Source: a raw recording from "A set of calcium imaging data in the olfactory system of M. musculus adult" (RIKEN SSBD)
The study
In vivo two-photon GCaMP imaging of the adult mouse olfactory system (sensory neurons, their axon terminals in glomeruli, and mitral/tufted cells), made to compare activity during different kinds of nasal airflow and during odors at several dilutions.

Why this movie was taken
It is one recording of that series, from the olfactory bulb of a living mouse, of mitral/tufted cells (dendrites in glomeruli, inferred). Labels suggest benzaldehyde at 1:100000 under continuous airflow instead of sniff pulses; the odor itself may be pulsed. A periodic-airflow recording (one artificial sniff per 0.6 s) is its counterpart. Both panels show the same 509 x 24 µm strip, 0.66 µm per pixel. Top: GCaMP fluorescence in gray (brighter with higher calcium). Bottom: dF/F against the mean of 41-46 s, blurred by 4 µm: black no change, red to yellow to white increase, blue to cyan decrease. 188 frames, 0.106 s apart, each the mean of 3 scans, cover 41.0-60.8 s of a 315 s recording. Odor times are not recorded; the first of six presentations is inferred at about 48 s. No motion or bleaching correction; detector offset not subtracted.

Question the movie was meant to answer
Does the calcium signal change around the inferred odor time under continuous airflow, and if so where, when and in which direction?

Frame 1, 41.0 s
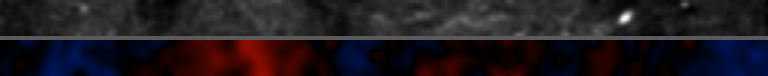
Mitral and tufted cells, the output neurons of the olfactory bulb, are probably seen here through their apical dendrites in the glomerular layer. Other work shows that each glomerulus gathers axons from sensory neurons expressing one odorant receptor. Those axons release glutamate onto the tufts, while periglomerular and short-axon cells add inhibition that can push output cells below their resting activity. Depolarization and spiking let calcium into the dendrites, and GCaMP reports it with a lag of tenths of a second or more. Sniffing normally delivers odor in pulses that synchronize this circuit; continuous flow removes that rhythm, so the experiment asks whether dilute benzaldehyde still excites or suppresses particular glomeruli.

The tissue is now in its pre-odor state, about 7 s before the inferred first presentation. GCaMP outlines dim, finely textured neuropil with darker gaps, perhaps glomerular borders or vessels, and one small, very bright structure, possibly a soma or a calcium-loaded process. Activity is uneven even at rest: one stretch roughly 100 µm wide, about the size of a glomerulus, sits modestly above its own baseline mean, while other patches sit slightly below. Because this frame belongs to the baseline window, these differences probably reflect spontaneous fluctuation, with noise or slight motion contributing, rather than odor coding.

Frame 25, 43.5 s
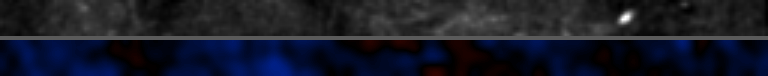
The output-cell tufts are still idling before the odor, and their resting calcium fluctuates patch by patch rather than settling into a pattern. The glomerulus-sized patch that began above its mean fell below it within about 0.8 s, returned to near baseline, and is slightly low again now. The neighbouring patch, across a dark gap, dipped and then rose while the first was falling, and the far end of the strip brightened briefly near 42.7 s before dropping back.

Because many swings stop near the dark gaps, and the neuropil within a patch rises and falls as one, they probably include spontaneous input shared by tufts within one glomerulus. In other recordings, ongoing receptor-neuron and tufted-cell activity occurs even without odor. Detector noise would not move a whole patch together, and the tissue stays within about a micrometre sideways, so a small change in depth is the main alternative, especially for the slight, widespread dip now. The very bright structure stays steady. These reversals, about a tenth of resting signal, set the bar: an odor response must be larger or longer-lasting than this.

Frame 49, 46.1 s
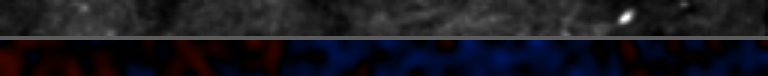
The output-cell tufts still show only weak, reversing calcium fluctuations about 2 s before the inferred odor, and the patch that began above its mean, second along the strip, is the most active. It rises with the first patch, more weakly raised, from about 43.8 to 44.4 s, and the long fibre-rich region joins them only briefly near 43.8 and 44.3 s. The second patch sinks by 44.7 s as the fibres lift slightly, jumps about 11% above its mean at 44.9 s as the fibres dip, and peaks again, near 13%, at 45.9 s. The far end is raised then too, while the fibres beside the dark gap sink to about 10% below their mean by 46.0 s.

The second patch usually rises and falls independently of the first, which favours input private to one glomerulus. The brief shared rise suggests that short-axon cells or centrifugal fibres sometimes coordinate several glomeruli; a slight shift in depth could do the same. No resting rise lasts a full second, so an odor response must outlast these rises or clearly exceed 13%.

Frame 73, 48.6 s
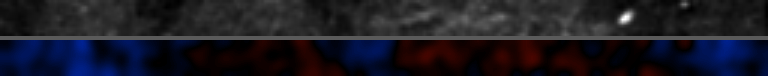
The output-cell tufts still show no sustained odor response about 0.6 s after the inferred onset, but the second patch's resting swings have become quicker and more local. Calcium rises weakly across the long, fibre-rich region from 46.4 s and is gone by about 47.1 s, when the second patch flashes alone. That patch, roughly 100 µm wide and bounded by dark gaps, then sinks to 12% below its mean at 47.6 s, jumps to 13% above it by 47.8 s and is low again by 48.2 s, while the first patch stays near its mean. The fibres beside the dark gap then dip about 10% at 48.3–48.4 s and largely recover by now.

The two patches moving apart supports input shared within one glomerulus, and a synchronous burst among its tufts is plausible. The quick fall does not need a depth shift: GCaMP6f, one common variant, decays in about 150 ms (PMC7378796), and in the periodic-airflow recording of this strip sniff-locked calcium reverses within 0.3 s.

The second patch's rise precedes the inferred odor time, which is itself uncertain. The gap-side dip begins near that time but is no deeper than at rest; odor may not yet have reached the receptors.

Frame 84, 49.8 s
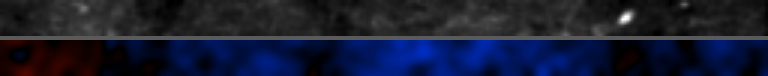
The output-cell tufts still show no sustained odor response about 1.8 s after the inferred onset and keep flickering patch by patch. The first patch jumps from 7% below to 6% above its mean between 48.6 and 48.8 s and is back at its mean by 49.1 s. The second patch peaks at 49.2 s, about 14% up, and the fibre-rich region one frame later. The second patch reverses by 49.4 s, while the fibre-rich region fades more slowly, then falls about 10% below its mean at 49.8 s as the first patch stays slightly raised.

The small bright points and the fibres brighten and dim in proportion to the neuropil around them instead of blurring into it, and the tissue hardly moves sideways. Changing calcium therefore explains these swings better than dendrites moving through the focal plane, though a small depth change cannot be excluded. The broad dip could begin inhibition by periglomerular or short-axon cells, or a brief loss of ongoing input; only persistence would support suppression.

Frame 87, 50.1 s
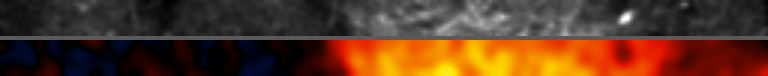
The tufts in the fibre-rich region now fire together, giving the first calcium rise that clearly exceeds resting flicker, about 2.1 s after the inferred odor onset. This region was still below its mean at 49.9 s and only slightly raised at 50.0 s, then jumps by about 50% within one frame across roughly 220 µm, so no direction of spread can be resolved. The fibres brighten in place and the increase stops near a dark gap, while the two patches beyond it stay near baseline. That favours calcium entry during a shared burst over a depth shift.

Benzaldehyde-driven receptor input, amplified by dendritic coupling among tufts, is the likely cause, but a large spontaneous burst remains possible until the rise lasts or recurs. Mouse glomeruli have a median effective diameter near 78 µm (PMC12686850), so this width suggests two or three adjacent ones responding together. The very bright structure changes little in proportion, and light from the neuropil around it could supply even that, so it probably belongs to a different or already calcium-loaded cell. The earlier dip did not persist, so it gives no support for suppression.

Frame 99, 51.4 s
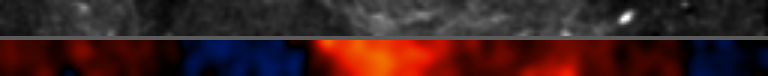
The output-cell tufts of the fibre-rich region hold their calcium high for over a second, which resting activity never did, and then let it fall. The rise peaks near 50.3 s at about 135%, sags to about 70%, recovers at 51.0 s and is much weaker by 51.4 s, when mainly the 80 µm or so beside the dark gap stays clearly raised. The second patch joins about 0.1 s late and more weakly, pulsing to 36% and 30% in step with the fibres, more than twice its largest resting rise. The first patch does the opposite, falling 12% below its mean at each peak.

This is a regional pattern: strong excitation, weak recruitment of one neighbour and suppression of another. In the periodic-airflow recording of this strip almost the same map appears, with the first patch again held low, so benzaldehyde drive is now much more likely than a spontaneous burst. The first patch's bright points dim with their surroundings rather than blurring, so inhibition through short-axon cells or a drop in receptor input explains its dips better than movement; some mitral/tufted glomeruli are suppressed by odor in other work (PMC11908152).

The two pulses, 0.6 s apart, resemble sniff-spaced pulses although sniff pulses are absent here; feedback inhibition, odor pulsing or residual breathing could set them. The unequal decay suggests separate glomeruli or tuft groups.

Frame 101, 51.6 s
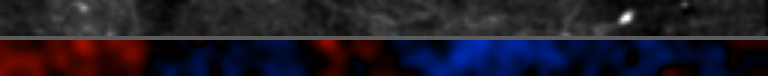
The output-cell tufts of the fibre-rich region lose their remaining calcium rise within about 0.2 s, ending a bout of roughly 1.4 s. The part beside the dark gap falls from clearly raised to weakly raised by 51.5 s and is near its mean now, with only its edge still positive. The rest of the region drops below its mean, so the gap side was again the last to decline, as expected if its tufts receive stronger or longer input.

Fading benzaldehyde drive or feedback inhibition could end the firing. The fall is steep but within the indicator's reach: in the periodic-airflow recording of this strip the same region falls from near its peak to slightly raised in about 0.4 s, just as here. The fibres dim without blurring, so no depth shift is needed.

The first patch, held low during the bout, overshoots to about 9% above its mean as the fibres fall silent. That could be release from inhibition or returning receptor input, but it is only slightly beyond resting flicker. Suppression of the fibres themselves would need this dip to persist.

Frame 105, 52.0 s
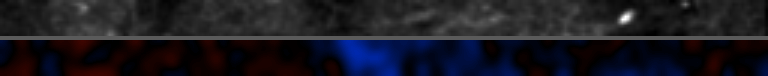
The output-cell tufts stay below their resting calcium after the bout, but the dip moves rather than deepening everywhere. By 51.7–51.8 s it covers the whole fibre-rich region and the neuropil beyond the very bright structure, while the first patch loses its rise. That breadth suggests a shared cause, such as feedback inhibition after the response or widespread withdrawal of excitation. By 52.0 s much of the far part is back near its mean, leaving roughly 45 µm beside the dark gap lowest.

The gap-side tufts, the last to decline, are therefore now the most depressed. Periglomerular feedback or an after-hyperpolarization following strong firing could do this, probably by lowering ongoing activity below its pre-odor level. The dark gap seems to encroach on this edge, but the fibres keep their place to within about a micrometre, so the edge is probably dimming rather than moving. The dip outlasts the brief one before the bout, but about 0.4 s is still within resting fluctuation.

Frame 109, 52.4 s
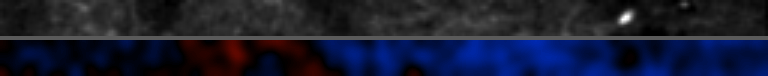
The output-cell tufts of the fibre-rich region remain below resting calcium, now for about 0.8 s after the bout, but the deepest part of the dip has moved. The gap-side tufts stay lowest until about 52.1 s, then partly recover. The rest of the region and the neuropil beyond the very bright structure sink gradually to 52.3 s, then more steeply by 52.4 s.

This weakens my idea that after-hyperpolarization follows the strongest firing, because the lowest calcium is no longer where the bout lasted longest. Short-axon cell inhibition or a loss of tonic receptor input could depress so broad an area. The second patch turns from slightly low to slightly raised within one frame at 52.3 s, but by only about 5%, within its resting flicker, so it does not show an opposing response. The fibres keep their relative contrast as they dim, which gives no sign of tissue tilting. A similar low phase follows the bout in the periodic-airflow recording of this strip, so suppression after the response is plausible.

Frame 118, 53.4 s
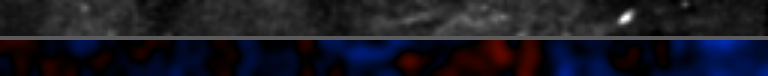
The output-cell tufts of the fibre-rich region stay mostly below resting calcium until about 53.3 s, so the low phase has now lasted roughly 1.7 s, longer than the bout and about twice the longest resting dip of the whole region. It averages about 7% below the pre-odor mean, easing near 52.8 s and deepening again at 53.1–53.2 s. Only the gap-side fibres were low as long before the bout, and more shallowly. The second patch gives up its small rise by 52.6 s and then dips along with the fibres at 53.0 s.

In the periodic-airflow recording of this strip the same region also falls, by about 11%, for close to 2 s after its bout. That repetition makes post-bout inhibition, after-hyperpolarization or reduced receptor input the likely explanation, although the movie cannot tell these apart. The first patch is slightly raised from 52.8 to 53.3 s, within resting flicker.

By 53.4 s, about 90 µm of fibres rises slightly above its mean within about 0.15 s, while the gap-side tufts remain low. This split again suggests separately driven subgroups; one frame cannot establish a second burst.

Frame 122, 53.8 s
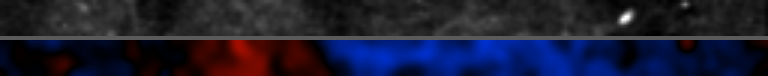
The output-cell tufts of the fibre-rich region do not build a second burst: their modest rise broadens until 53.5 s, breaks up by 53.6 s and reverses into a dip by 53.7 s. By 53.8 s the dip is deeper, about 13% below the mean, and covers nearly all the neuropil from the dark gap to the far end, including far tissue that was briefly raised at 53.6 s. Across the gap, the second patch, about 110 µm wide, brightens within one frame at 53.6 s and stays raised.

Short-axon cells excited by the second patch could inhibit their neighbours, and the order fits, since its rise comes just before the deep dip. The speed does not argue against calcium: in the periodic-airflow recording of this strip the fibres swing by about 20% within 0.3 s at each sniff. The fibres also keep their relative contrast as they dim, so a depth shift is possible but not shown. One coincidence cannot prove inhibition, because the fibres were already tending low after the bout. The second patch's rise, about 11%, is too small and brief to call an odor response.

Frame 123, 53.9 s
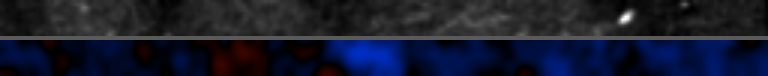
The output-cell tufts on both sides of the dark gap relax toward resting calcium together within one frame. In the second patch, the rise shrinks to a weak remnant about 40 µm wide, while the dip across most of the fibre-rich region becomes shallow. If short-axon cells driven by the second patch were holding the fibres down, both should ease as that drive stops, and this is roughly what happens; a shared change in input or a brief depth shift would look similar. One frame cannot separate them, since sniff-locked calcium in this tissue can move as quickly.

The exception is about 50 µm of neuropil beside the gap, which stays about 12% below its mean, as it was also lowest at 52.0 s and still low at 53.4 s. The gap-side tufts, where the bout lasted longest, may carry a local after-effect such as periglomerular inhibition or after-hyperpolarization. The fibres there keep their place, so encroachment by the dark gap is a weaker explanation. No new odor-driven excitation is evident.

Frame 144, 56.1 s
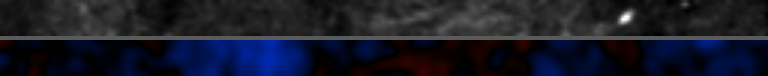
The output-cell tufts have returned to weak, reversing fluctuations, with no second burst about 8 s after the inferred odor onset. About 100 µm of the fibre-rich region rises modestly at 54.6–54.7 s together with the second patch and the far end, but the rise is gone by 55.0 s, well short of the bout near 50 s. The first patch dips about 7% at that same moment, its small points dimming with the rest of it. This faintly repeats the bout's opposition between the first patch and the others, so inhibition between glomeruli is possible, though the change is no larger than resting flicker.

The gap-side deficit does not persist unbroken: it is gone by about 54.5 s, returns by 55.4–55.8 s and lifts again by 56.1 s. This weakens the local post-bout inhibition I favoured at 53.9 s. The lowest calcium is now in the second patch, across about 90 µm, while some fibres are slightly raised. Glomerulus-wide inhibition could do this, but it needs to last. The frequent shallow dips across the strip may partly reflect uncorrected bleaching relative to the early baseline, rather than reduced tonic input.

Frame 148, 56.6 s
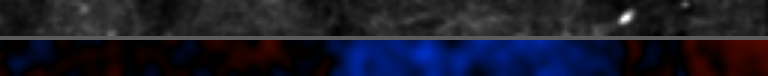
The output-cell tufts still show no sustained odor response, and the second patch's dip proves not to be lasting inhibition. That patch is nearly back to its mean at 56.2 s, low again with the first patch at 56.4 s, and then both turn weakly positive by 56.5 s. Such alternation, by less than a tenth, matches the resting flicker seen before the odor; a GCaMP signal that follows single sniffs in this strip could report it, so movement is not required.

The fibre-rich region declines in steps, first beside the dark gap at 56.4 s, then across about 190 µm by 56.6 s, to about 10% below its mean. Withdrawal of tonic input or short-axon cell inhibition could lower calcium there. The fibres dim without losing relative contrast, while the first patch is merely at its mean, so there is no clear opposition that would point to tilt. The far end flips from low to raised within the last frame, a reminder that each stretch has its own rapid fluctuations. These rebounds show that bleaching, which I raised at 56.1 s, can add only a slow offset.

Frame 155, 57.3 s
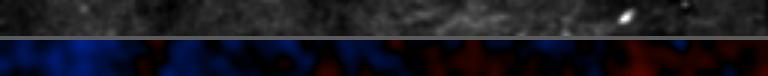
The output-cell tufts pass through a shared low-calcium phase and recover, without a second burst about 9 s after the inferred odor onset. The fibre-rich dip persists for roughly 0.6 s, at 10–13% below its mean, and by 56.8–56.9 s the second patch and the far end have joined it.

Recovery is more gradual: the dip is shallower at 57.1 s, the second patch and far end near their means by 57.2 s, and the middle fibres slightly raised at 57.3 s. A temporary loss of tonic receptor input, or broad short-axon inhibition, fits this slower pace. The very bright structure barely changes in proportion, arguing against a uniform loss of illumination, though not a depth shift.

At 57.3 s the first patch turns low just as the fibres recover, but by only about 6%, within its resting flicker, and its bright points dim without blurring. Earlier resting swings also crossed several patches, and this dip comes long after the bout, so odor-evoked suppression is not supported here.

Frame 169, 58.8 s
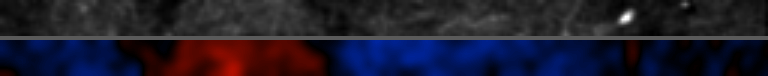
The tufts of the second patch swing from low to high calcium, while those of the fibre-rich region across the dark gap sink, about 10.8 s after the inferred odor onset. The patch is lowest at 57.8 s, only weakly raised at 58.0 s and slightly low again at 58.4 s. It then brightens over about 0.4 s until nearly its full 120 µm width is raised by about 11% at 58.8 s. The far end has its own brief rise, also about 11%, at 58.0 s.

This slower build-up fits accumulating calcium from shared input. Short-axon cells driven by the patch could deepen the fibres' dip, which spreads to about 180 µm, but cannot have started it: gap-side tufts were already low at 57.5 s, when the patch was low too. The patch's rise is no larger than its swings before the odor, so spontaneous input is enough to explain it. Delayed odor excitation is possible, but the rise must last.

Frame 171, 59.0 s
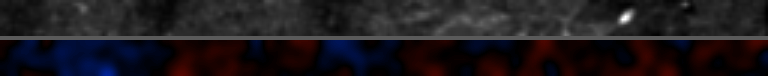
The output-cell tufts of the second patch lose most of their rise within one frame, so the slow build-up to 58.8 s does not become a delayed odor response. The fibre-rich region is still low across most of its length at 58.9 s, then turns weakly raised by 59.0 s, leaving about 50 µm beside the dark gap low.

That order, patch first and fibres about 0.1 s later, would fit short-axon inhibition lifting once its drive stops. The changes are quick, but sniff-locked calcium in the same strip under periodic airflow reverses just as fast, and the fibres brighten without gaining relative contrast, so a depth shift is possible rather than probable. A single such sequence at resting amplitude cannot establish inhibition. The first patch stays slightly low throughout, keeping its own time course. The weak rise in the fibres is within resting flicker, not a second burst.

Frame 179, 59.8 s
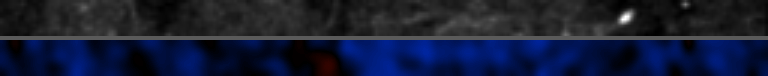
The output-cell tufts enter another broad low-calcium phase about 11.3 s after the inferred odor onset, with no second burst. About 110 µm of the fibre-rich region and the second patch rise together at 59.1 s, then both fall below their means by 59.3 s. The fibres stay low for about 0.5 s. The second patch nearly recovers at 59.7 s, and the first rises weakly across about 85 µm at 59.5 s, before both turn low at 59.8 s.

Withdrawal of tonic input or broad short-axon inhibition could hold the fibres down, and a fall over two or three frames is within GCaMP's reach in this tissue. A faint process in the dark gap shows again as a small raised spot beside the lowered gap-side tufts. The same spot came and went before the odor, so it does not mark a new focal plane; it may be a dendrite with its own activity. The strip-wide dip at 59.8 s may include slow bleaching, and its size is ordinary for this region, so odor-evoked suppression this late remains unproven.

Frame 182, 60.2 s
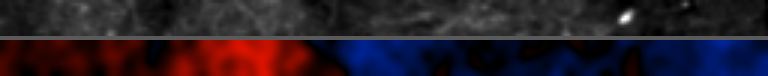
The tufts of the second patch go from low to strongly raised calcium in about 0.2 s, roughly 12 s after the inferred odor onset. The whole strip is still low at 60.0 s. About 50 µm in the patch's centre rises first at 60.1 s, then about 95 µm is raised at 60.2 s, reaching 18%, with a weaker rise across the first patch.

A shared burst is plausible: GCaMP can rise this fast, a local start followed by recruitment fits coupled tufts, and the fibre-rich region recovers slightly instead of sinking in a see-saw. A few thin processes stand out before the rest of the patch, as expected if some dendrites fire first; the same patch shows thin processes when it responds in the periodic-airflow recording. Refocusing could still contribute, though the tissue does not shift sideways. The rise is the patch's largest since the bout but only half its size then, so delayed odor excitation needs persistence.

The rapid rebound leaves bleaching little role in the strip-wide dip.

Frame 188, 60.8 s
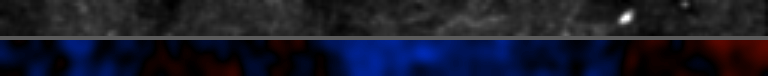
The output-cell tufts of the second patch lose their late burst, which lasted only about 0.5 s and so gives no support for delayed odor excitation. Their calcium weakens sharply by 60.3 s, lingers across about 110 µm at 60.4 s, and is below its mean by 60.6 s. This stepped decline fits calcium clearance, so a brief spontaneous burst is plausible; the small undershoot is within the patch's resting range.

The fibre-rich tufts are weakly raised in places at 60.4–60.5 s, then sink, lowest across about 120 µm beside the dark gap by 60.8 s. Because they sink after the patch has fallen, inhibition driven by its burst is unlikely. The far end rises only in the last frame.

The 1.4 s fibre-rich bout near 50 s remains the best candidate for benzaldehyde excitation. It did not recur here, but nearly the same map appears once in the periodic-airflow recording, as expected of one odor presentation in each. The fibres' fall below baseline for about 1.7 s after the bout also has a counterpart there, whereas the later dips do not stand out from ordinary fluctuation. The remaining presentations could test whether both repeat.

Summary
Mitral and tufted cell dendrites, inferred here, receive glutamate from receptor neurons within glomeruli, while periglomerular and short-axon cells restrain them. Firing lets calcium in, which GCaMP reports with a lag.

From 41 to about 49.9 s, the tufts showed patchy calcium fluctuations, at most about 14%, that usually reversed within a second, both before and just after the inferred odor time (48 s). At 50.0–50.1 s the fibre-rich region brightened together across about 220 µm, with a weaker rise toward the far end. It peaked near 50.3 s at about 135%, sagged to about 70%, recovered at 51.0 s and ended by 51.6 s, last beside the gap. The second patch joined about 0.1 s late, pulsing to 36% and 30%, while the first patch fell 12% at each peak. The fibre-rich region then stayed about 7% low until about 53.3 s.

Afterwards, weak rises and dips alternated until 60.8 s. The second patch had brief rises at 53.6, 58.8 and 60.2 s. The tissue stayed within about a micrometre sideways and textures dimmed without blurring, so movement is not needed to explain these reversals, though small depth shifts cannot be excluded.

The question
Yes, with an uncertain onset. About 2 s after the inferred onset, calcium rises strongly in the fibre-rich region for roughly 1.4 s, weakly in the second patch and moderately at the far end, and falls in the first patch. The 50.1 s frame shows the start; 50.3 and 51.0 s show the full pattern, and 51.6 s its end.

Benzaldehyde is the likely cause, because the periodic-airflow recording of the same strip shows nearly the same map, starting at 49.0 s with a similar peak. A low phase follows the bout in both recordings, so brief suppression after the response is likely, whether from inhibition or reduced input; later dips prove nothing. Before the odor, periodic airflow drives the first patch up and down by about 20% at each sniff, and continuous flow removes that rhythm while leaving the odor response about as strong. The 1.1 s difference in start cannot be interpreted without odor times, and each condition gives one presentation here.

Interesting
1. The first patch fell as the fibre-rich region rose, and in the periodic recording it was also held low and lost most of its sniff-locked rises during the bout. Short-axon inhibition between glomeruli or odor-suppressed receptor input could do this. I am fairly sure of the opposite sign, unsure of the cause. Imaging receptor axon terminals in the same glomerulus, or blocking GABA receptors, would separate these.

2. The bout pulsed twice, 0.6 s apart, close to the sniff spacing of the other recording although sniff pulses are inferred to be absent here. Feedback inhibition, odor pulsing or residual breathing could set the rhythm. I am sure of the two pulses, unsure what paces them. Airflow and respiration traces with repeated presentations would tell.

3. The bout stopped near a dark gap and faded last in about 80 µm beside it. With mouse glomeruli near 78 µm across (PMC12686850), the region probably holds two or three, driven differently. The very bright structure rose by only about 39% at the peak, and light from nearby neuropil could supply that, so it may be an unresponsive or calcium-loaded cell. Glomerular labelling and a structural stack would test both.

